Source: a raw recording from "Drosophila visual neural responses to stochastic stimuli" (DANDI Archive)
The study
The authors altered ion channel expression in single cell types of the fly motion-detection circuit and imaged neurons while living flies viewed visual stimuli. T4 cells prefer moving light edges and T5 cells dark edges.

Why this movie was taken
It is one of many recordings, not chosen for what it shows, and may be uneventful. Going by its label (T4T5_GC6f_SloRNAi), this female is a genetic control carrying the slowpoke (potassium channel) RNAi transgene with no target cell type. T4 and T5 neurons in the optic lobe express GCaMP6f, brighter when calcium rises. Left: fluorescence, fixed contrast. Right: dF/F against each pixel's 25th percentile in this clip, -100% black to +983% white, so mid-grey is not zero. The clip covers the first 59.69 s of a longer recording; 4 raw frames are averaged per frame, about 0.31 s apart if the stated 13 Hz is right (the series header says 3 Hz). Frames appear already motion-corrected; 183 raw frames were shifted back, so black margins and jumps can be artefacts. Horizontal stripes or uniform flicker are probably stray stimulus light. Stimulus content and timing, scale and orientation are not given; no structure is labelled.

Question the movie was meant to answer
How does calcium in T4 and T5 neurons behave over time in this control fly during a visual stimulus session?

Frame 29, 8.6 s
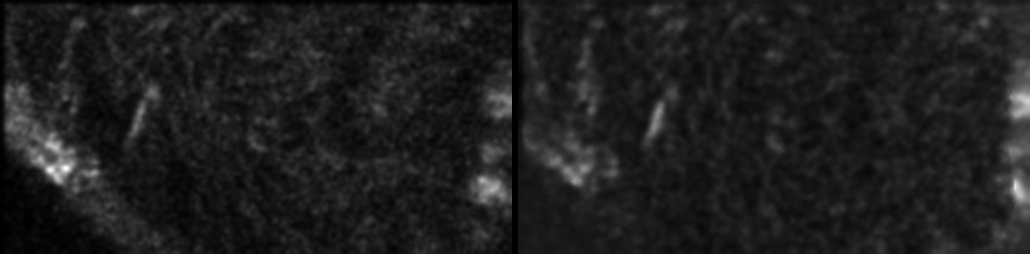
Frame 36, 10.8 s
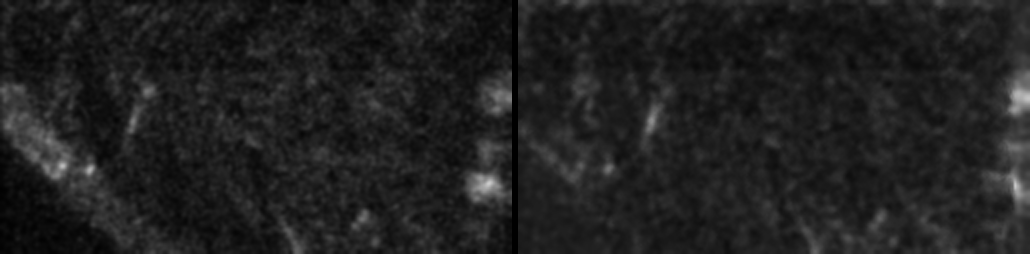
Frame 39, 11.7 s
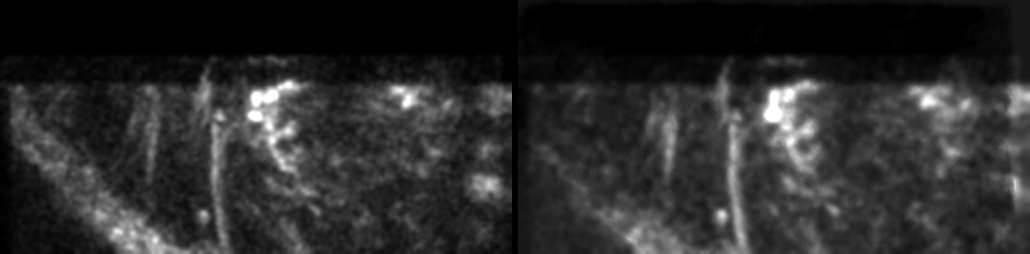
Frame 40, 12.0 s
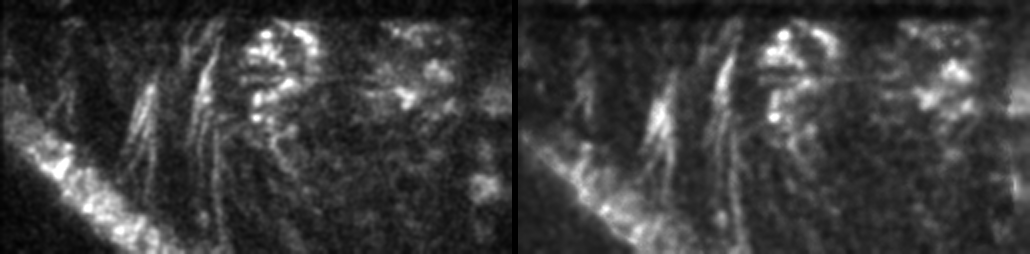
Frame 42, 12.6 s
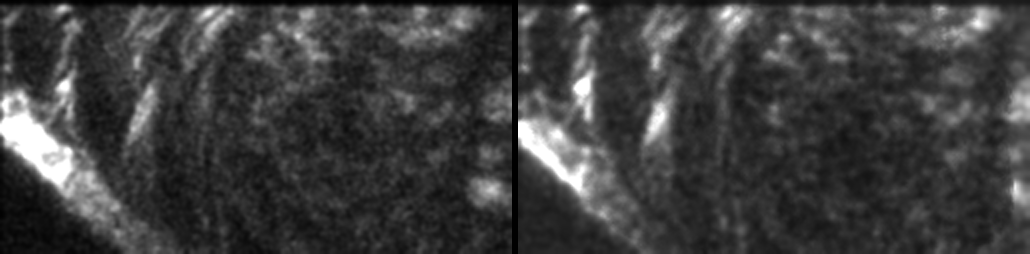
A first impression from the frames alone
An isolated early event that does not seem to recur one stimulus cycle later, perhaps activity of one cell or a few not driven by the edge. Frames: the patch and neurite light together from about 7.7 s, at or before the detectable light rise (about 8.5 s), and stay high for nearly 2 s, longer than many wave transients. The patch lies mid-band, although the following wave enters from the near end. At 34.2 s a kinked neurite in about the same place is seen joining the band near where the compact spot was, so patch, spot and neurite may be dendrite, proximal axon and axon of one cell or a small group. The starts of waves 1 and 5 (10.8 and 59.1 s) look alike and suggest a cycle of about 48 s, so a locked precursor should reappear at about 56-59 s; at 56.0 and 57.8 s the band is quiet. Inference: this may be spontaneous or state-dependent activity, not an early edge response.

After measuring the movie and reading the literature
Early glow probably marks the moving edge's start
A small group of motion-sensing fly neurons lit up a few seconds before the main wave; the glow is real, but this fly's view had shifted before it could be seen again, and in two of five other flies a strong early signal came back on the stimulus schedule, so an ordinary response to the visual stimulus is more likely than spontaneous activity.

The test that would settle this, the same tissue at the same stimulus phase, cannot be run on this clip: the view drifts away before the phase returns, and no stimulus log is stored.

What is seen: one event in one fly. A patch in the band leaves a steady baseline at 7.7 s and peaks 42 SD above it; neurite and spot follow within 0.4 s and all stay above half height for about 2.8 s. Frames 26-36 are steady and the far band is nearly flat, so movement and stray light are unlikely.

The spontaneous reading rests on two arguments. First, that it begins at or before the light rise. The light starts up at 7.96 +/- 0.15 s in the dark corner, or 8.28 +/- 0.13 s in another set of dark pixels. The patch thus begins with the light or at most slightly before it is detectable, and four-frame averaging hides finer order. Second, that it does not return one cycle later. It does not in those pixels, but fine structure matches the opening view at only 0.11-0.18 from about 39 s on, against 0.93 within the baseline. The absence is uninformative.

Other flies supply indirect evidence. All six share one light schedule. In 1 of 5, a same-genotype control, a compact band patch with a neurite peaks at 9.8 s, then again at 37.5 and about 58 s. In a second of 5, an Mi1 control, the early signal is mostly terminals with diffuse band brightening and returns at 57.2 s. A search over all later windows finds the best match at 57.8 s in both (r = 0.82 and 0.79), with stable planes. A third is weak (0.31 at 58.1 s). The other two do not repeat, and one of these, the CT1 control, shows isolated events at 28-31 and 54 s without a common phase.

I infer, at about 80%, an ordinary light-driven response of a local group of T4 dendrites and axons. T4 identity, the exact stimulus and the cause in this fly are untested. Against it: no repeat here, strong repeats in only 2 of 5, an onset 1.2 s earlier than in the matching control, and an unexplained double response per sweep, present in three flies. A single-cell origin cannot be settled, though a kinked neurite joins the band near the spot at 34.2 s.

The source paper could not be opened. Local retinotopic T4/T5 edge responses are established in PMC8769539, so nothing new is established here. The rest of the recording, aligned by cycle, would decide it only if the opening plane returns.

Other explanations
Spontaneous or state-dependent activity of one or a few cells, about 15%. For: one occurrence; possible slight lead over the detectable light; isolated events in 15982477 near 28-31 and 54 s, not at one stimulus phase, so such events can occur in this preparation. Against: coincidence with the first light rise; no comparable event in quiet windows 2-7.4 and 16-21 s of the main movie (the 27-31.5 s window is also empty but the plane had partly changed); same-phase recurrence in 2 of 5 other flies.
Movement, focus or registration artefact, about 2%. Against: frames 26-36 are steady and the change is confined to patch, spot and neurites.
Stray light, under 1%. Against: the corner rises by about 2 units to 9.2 s against +70 in the patch.
Onset transient instead of edge sweep: a variant of the best explanation, not separable here.
One cell or several: cannot tell. The kinked neurite at 34.2 s joins the band near the spot, but a later top-edge neurite group is also active and no scale is stored.

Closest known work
Nearest opened: PMC8769539 (passages). Same: GCaMP6f in retinotopic T4/T5, ON and OFF edges crossing a screen, local cells with local receptive fields. Differs: lobula plate terminals, 20 deg/s, another screen; no early patch in the passages read. What is left as new: nothing established; only an unexplained double response per sweep.
PMC13211874 (opened, passages): T4/T5 sessions begin with moving ON and OFF edges for cell selection; no early patch in the passages read.
PMC5582866 (opened, passages): direction selectivity to gratings and edges, retinotopic columns; no spontaneous event in the passages read.
PMC12488493 (not opened, abstract only): layout of T4/T5 preferred directions across the eye.
PMC10168698 (not opened, abstract only): walk-related activity across the brain, a lead for the state-dependent rival.

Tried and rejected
Recurrence along the band at 56.2-58.8 s: none, but plane changed. Apparent rise of the near-end box at 57-59 s: gone after subtracting stray light along the band. Mirrored event at 36-39 s in the main movie: weak near-end rise (+8.7 units) and bright top-edge neurites at 36.8-38.8 s; suggestive only, as the plane was changing. Blind window search in the main movie: best matches are the two light waves (0.58 at 33.2 s, 0.50 at 12.3 s), nothing at 57-58 s; uninformative for the same reason. In 15982477 the early mask fell on noise and fixed bright spots; its best match, 0.52 at 21.5 s, is not at the cycle phase. In 15982882 the 58.1 s match (0.19) is no better than other windows. One onset fit failed (main, second rise, darkest-pixel set).
Could processing produce it? Four-frame averaging blurs onsets by 0.31 s, so order against light below about 0.3 s is not resolved. Fixed contrast and dF/F do not create it: it is plain in the fluorescence panel. The 60 s excerpt from a 12,762-frame recording allows only one repeat of the phase, and registration shifts plus plane drift remove that one; the 'no recurrence' is thus a product of the excerpt and drift.

